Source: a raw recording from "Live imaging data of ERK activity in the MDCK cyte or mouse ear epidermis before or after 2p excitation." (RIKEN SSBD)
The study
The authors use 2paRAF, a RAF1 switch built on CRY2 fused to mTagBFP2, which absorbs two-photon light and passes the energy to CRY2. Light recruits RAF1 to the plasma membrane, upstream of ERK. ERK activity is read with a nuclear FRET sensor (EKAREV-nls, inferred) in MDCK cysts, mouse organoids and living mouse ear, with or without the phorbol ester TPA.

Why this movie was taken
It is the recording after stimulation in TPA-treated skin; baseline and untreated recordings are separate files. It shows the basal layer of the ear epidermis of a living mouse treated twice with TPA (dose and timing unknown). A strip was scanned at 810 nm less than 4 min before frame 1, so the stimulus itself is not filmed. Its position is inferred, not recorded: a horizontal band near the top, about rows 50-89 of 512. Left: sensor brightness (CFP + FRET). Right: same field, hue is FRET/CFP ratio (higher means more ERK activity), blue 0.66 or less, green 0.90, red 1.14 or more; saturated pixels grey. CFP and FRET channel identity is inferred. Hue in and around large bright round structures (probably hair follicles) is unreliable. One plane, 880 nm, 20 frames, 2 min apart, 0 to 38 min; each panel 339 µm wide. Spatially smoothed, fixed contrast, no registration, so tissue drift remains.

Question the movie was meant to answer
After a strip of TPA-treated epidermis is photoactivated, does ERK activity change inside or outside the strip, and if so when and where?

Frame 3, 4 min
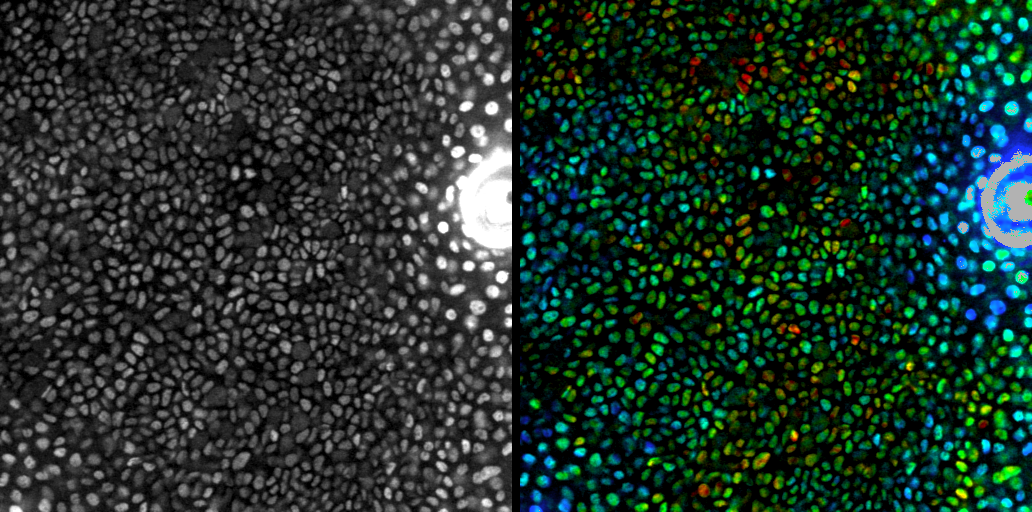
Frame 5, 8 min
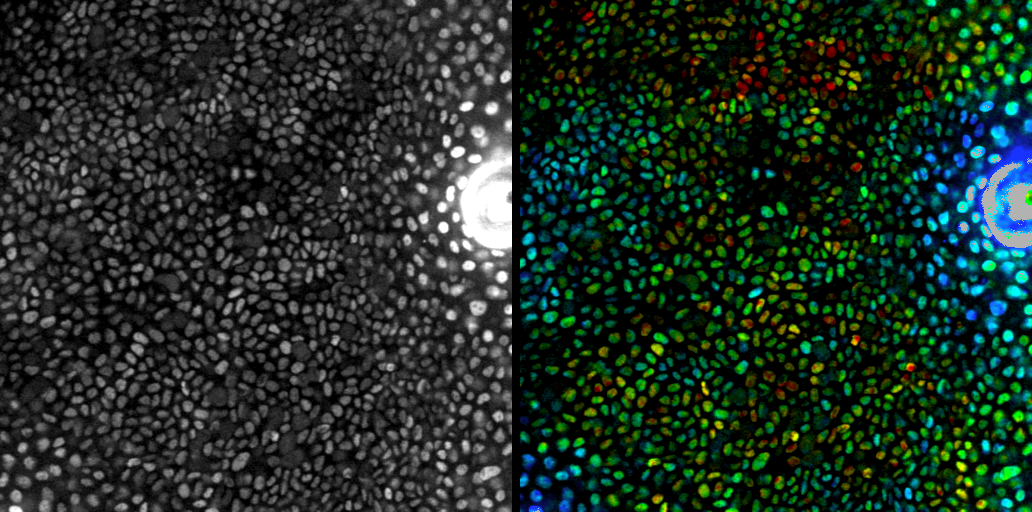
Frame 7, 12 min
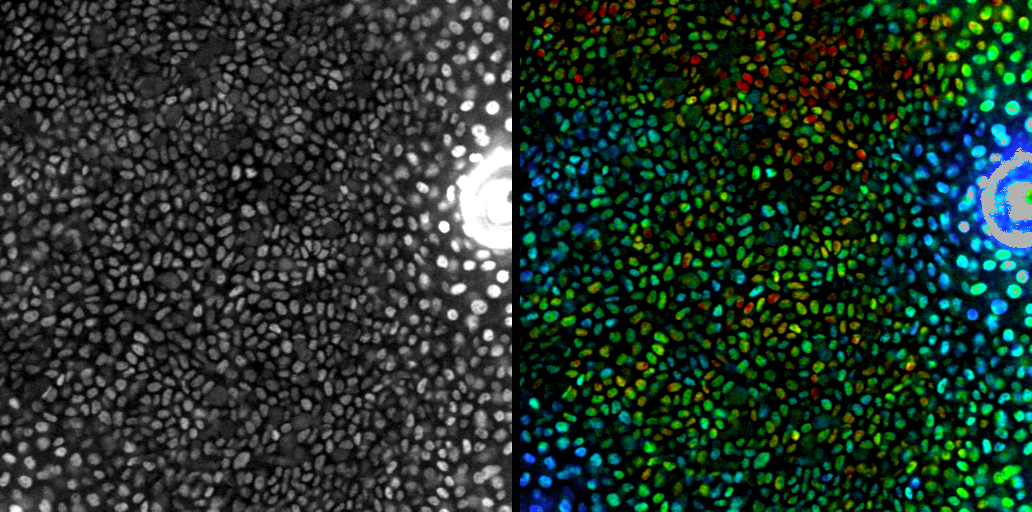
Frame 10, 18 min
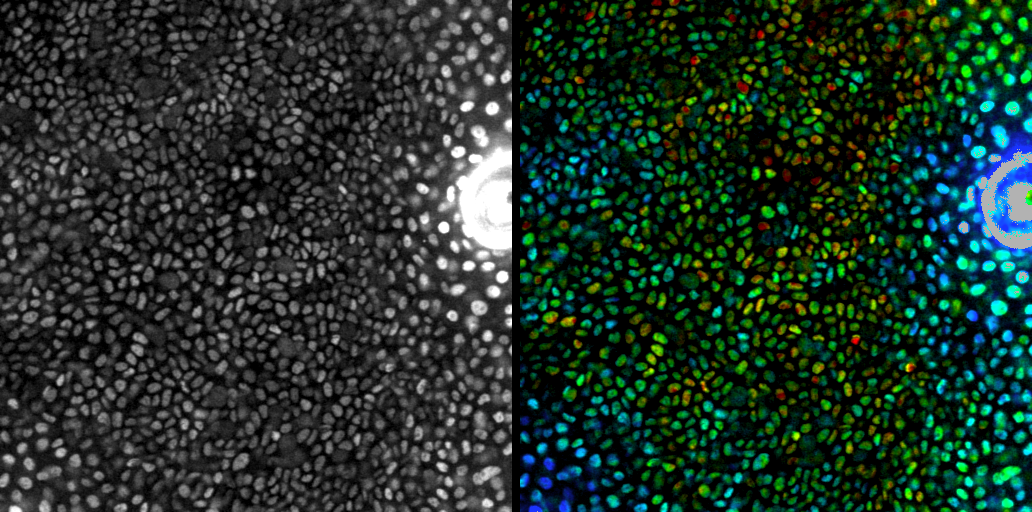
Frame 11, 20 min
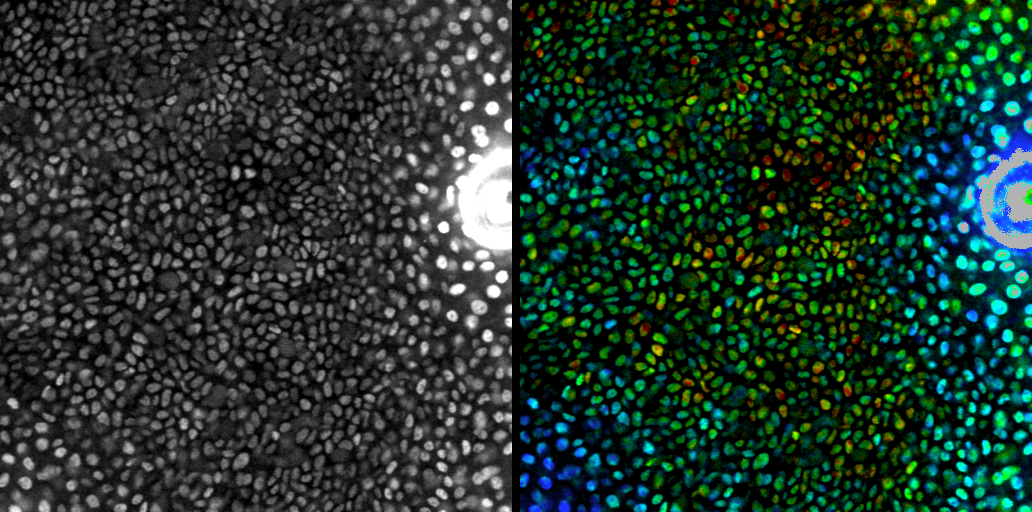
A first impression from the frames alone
Relay is one-sided: cells under the strip's far end stay low although the adjacent lit cells fire. Frames: the lit cells at this end activate, yet the rows directly below keep a low EKAREV ratio and look slightly lower still between about 4 and 16 min, giving a sharp border. The far end is also the first part of the strip to shut off. Inference: a briefer pulse there may release too little ligand, or the neighbours may be refractory after an earlier burst, receive less TPA, or express less receptor. This would be a local threshold for relay within one tissue.

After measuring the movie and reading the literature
ERK signal spreads late into one skin patch
In one TPA-treated mouse ear, fewer cells below the far end of a light-activated strip showed raised ERK in the first 14 minutes than below the rest of it (10 of 30 against 32 of 41), and most cells deeper in that patch rose 10-20 minutes later; why is not settled.

The tests that would make this a mechanism came out against it or could not be run. Inside the patch below the strip's far end, cells that had just fired were elevated at 6-14 minutes as often as cells that had not (12/44 and 8/36). Below the rest of the strip, recently active cells were mostly elevated (14/19). In unlit tissue one test agrees with refractoriness and another points the opposite way. Re-lighting at set delays cannot be done here.

What is seen is narrower than the first reader's title. Without TPA only the lit strip rises. With TPA, unlit neighbours rise too, unevenly. Just below the strip, 10/30 cells at the far end and 32/41 elsewhere stood more than 5% above their early baseline at 6-14 minutes (p=0.0002, treating neighbouring cells as independent). Matching initial ratios leaves a difference, 2.9% against 9.5%. But measured from the first post-stimulus frames the counts are 11/30 and 24/41 (p=0.09), a spatial-block bootstrap includes zero, and at the extreme end 6/12 adjacent cells did rise. Deeper, rows 140-210, the contrast versus early baseline is 10/50 against 40/69.

The sharp border is mostly old: the patch read low throughout baseline, and the strip-to-below step is equal at both ends during the response. The dip is the tail of a spontaneous burst that crossed the patch in the last minutes of baseline. The deeper cells are not permanently unresponsive: 41/50 rise at 24-34 minutes. Cells nearest the far end never rise much.

The far end is the weakest and briefest lit segment, yet 20/25 cells above it rose against 5-9/25 in baseline windows; by early baseline it is only 12/25. Above the right end 5/28 rose. A weak sender is therefore not a sufficient account, unless the strip, whose position is inferred, is tilted.

Four causes stay open: a transient refractory patch (30%), a fixed local difference (25%), a weak sender (20%) and chance or unrelated spontaneous waves (20%). Depth or ratio bias is less likely (5%). All counts come from one strip in one animal, read from colour-coded, smoothed images rather than raw channels.

Spontaneous bursts, and cells that do not respond to them, are known in doubly TPA-treated ear skin (PMC4337632). What remains is one example of uneven, delayed spread from a lit strip. The source paper was not found. Lighting the same strip repeatedly at set delays after a burst would separate refractoriness, which should recover, from a fixed difference, which should not.

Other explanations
Fixed local difference (receptor, TPA dose, cell state), about 25%. For: low ratio throughout baseline; rows 95-130, x<80 reach only 106-108%; burst and non-burst cells respond alike. Against: rows 140-210 burst in baseline and rise later.

Weak, brief sender, about 20%. For: left strip AUC 0.99-1.28 against 1.7-2.5 elsewhere; 20/29 against 35/41 strip cells rise. Against: 20/25 cells above the same segment rise; strip response does not predict adjacent response over 12 bins (rho 0.34, p=0.28).

Chance, patchy spread or a separate spontaneous wave in an active TPA field, about 20%. For: one strip; another unprompted burst at lower left at 6-14 min; block bootstrap below the strip includes zero; baseline windows already reach 16-17/30 cells rising in the left patch. Against: count versus early baseline.

Depth or ratio bias, about 5%: explains part of the absolute border, not fold changes at matched ratio; brightness similar.

Strip position: inferred; a strip tilted upward at the left would mimic one-sided spread. Later peaking above it (12-14 versus 8-10 min) argues against, without excluding it.

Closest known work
Nearest: PMC4337632 (Hiratsuka 2015, opened by passages). Same: mouse ear basal layer, double TPA, spontaneous radial ERK bursts (SPREADs), EGFR- and ligand-dependent, about 1.5 um/min, radius about 48 um, with responder and non-responder cells. Differs: no lit strip, and no test of whether a recent burst blocks the next in the passages read; they report bursts repeating from one spot. Left as new: only the asymmetric, delayed spread next to a lit strip in one animal; non-responders and patchy spread are already known.
PMC10632249 (opened, passages): commentary on repeated ERK waves in zebrafish scales and planarians; no refractory test seen.
PMC11308913 (opened): ARCOS wave quantification; no match for 'refractory'.
PMC7383902 (opened): FRET imaging review; returned passages have nothing on 2paRAF.
PMC8548211 (not opened, abstract): redundant EGFR ligands in ERK waves; ligand supply, not receiver history.

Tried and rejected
Raw block kymographs mix static level with change. My first draft leaned on mean rises versus post 0-2 min; with counts and spatial blocks the contrast directly below the strip is not significant, so it was narrowed. The negative correlation in a check shares the starting level between both terms and vanishes against early baseline. Binned and shifted-map tests did not generalise refractoriness. Inter-peak intervals ignore the unknown gap between recordings. The baseline-window null in a check used means; in counts, late baseline windows overlapping the spontaneous burst give 16-17/30 rising cells on the left.

Could processing have produced it? Colour decoding saturates above 1.14 and below 0.66, which compresses strip peaks, and no raw channels were available. Spatial smoothing may leak a few pixels; rows 90-98 were left out, and later row limits kept the sign. One plane, not a projection. Whole-field brightness varies by several per cent every four frames; same-frame contrasts largely cancel it. Five-frame averaging blurs timing. One failed run was redone.

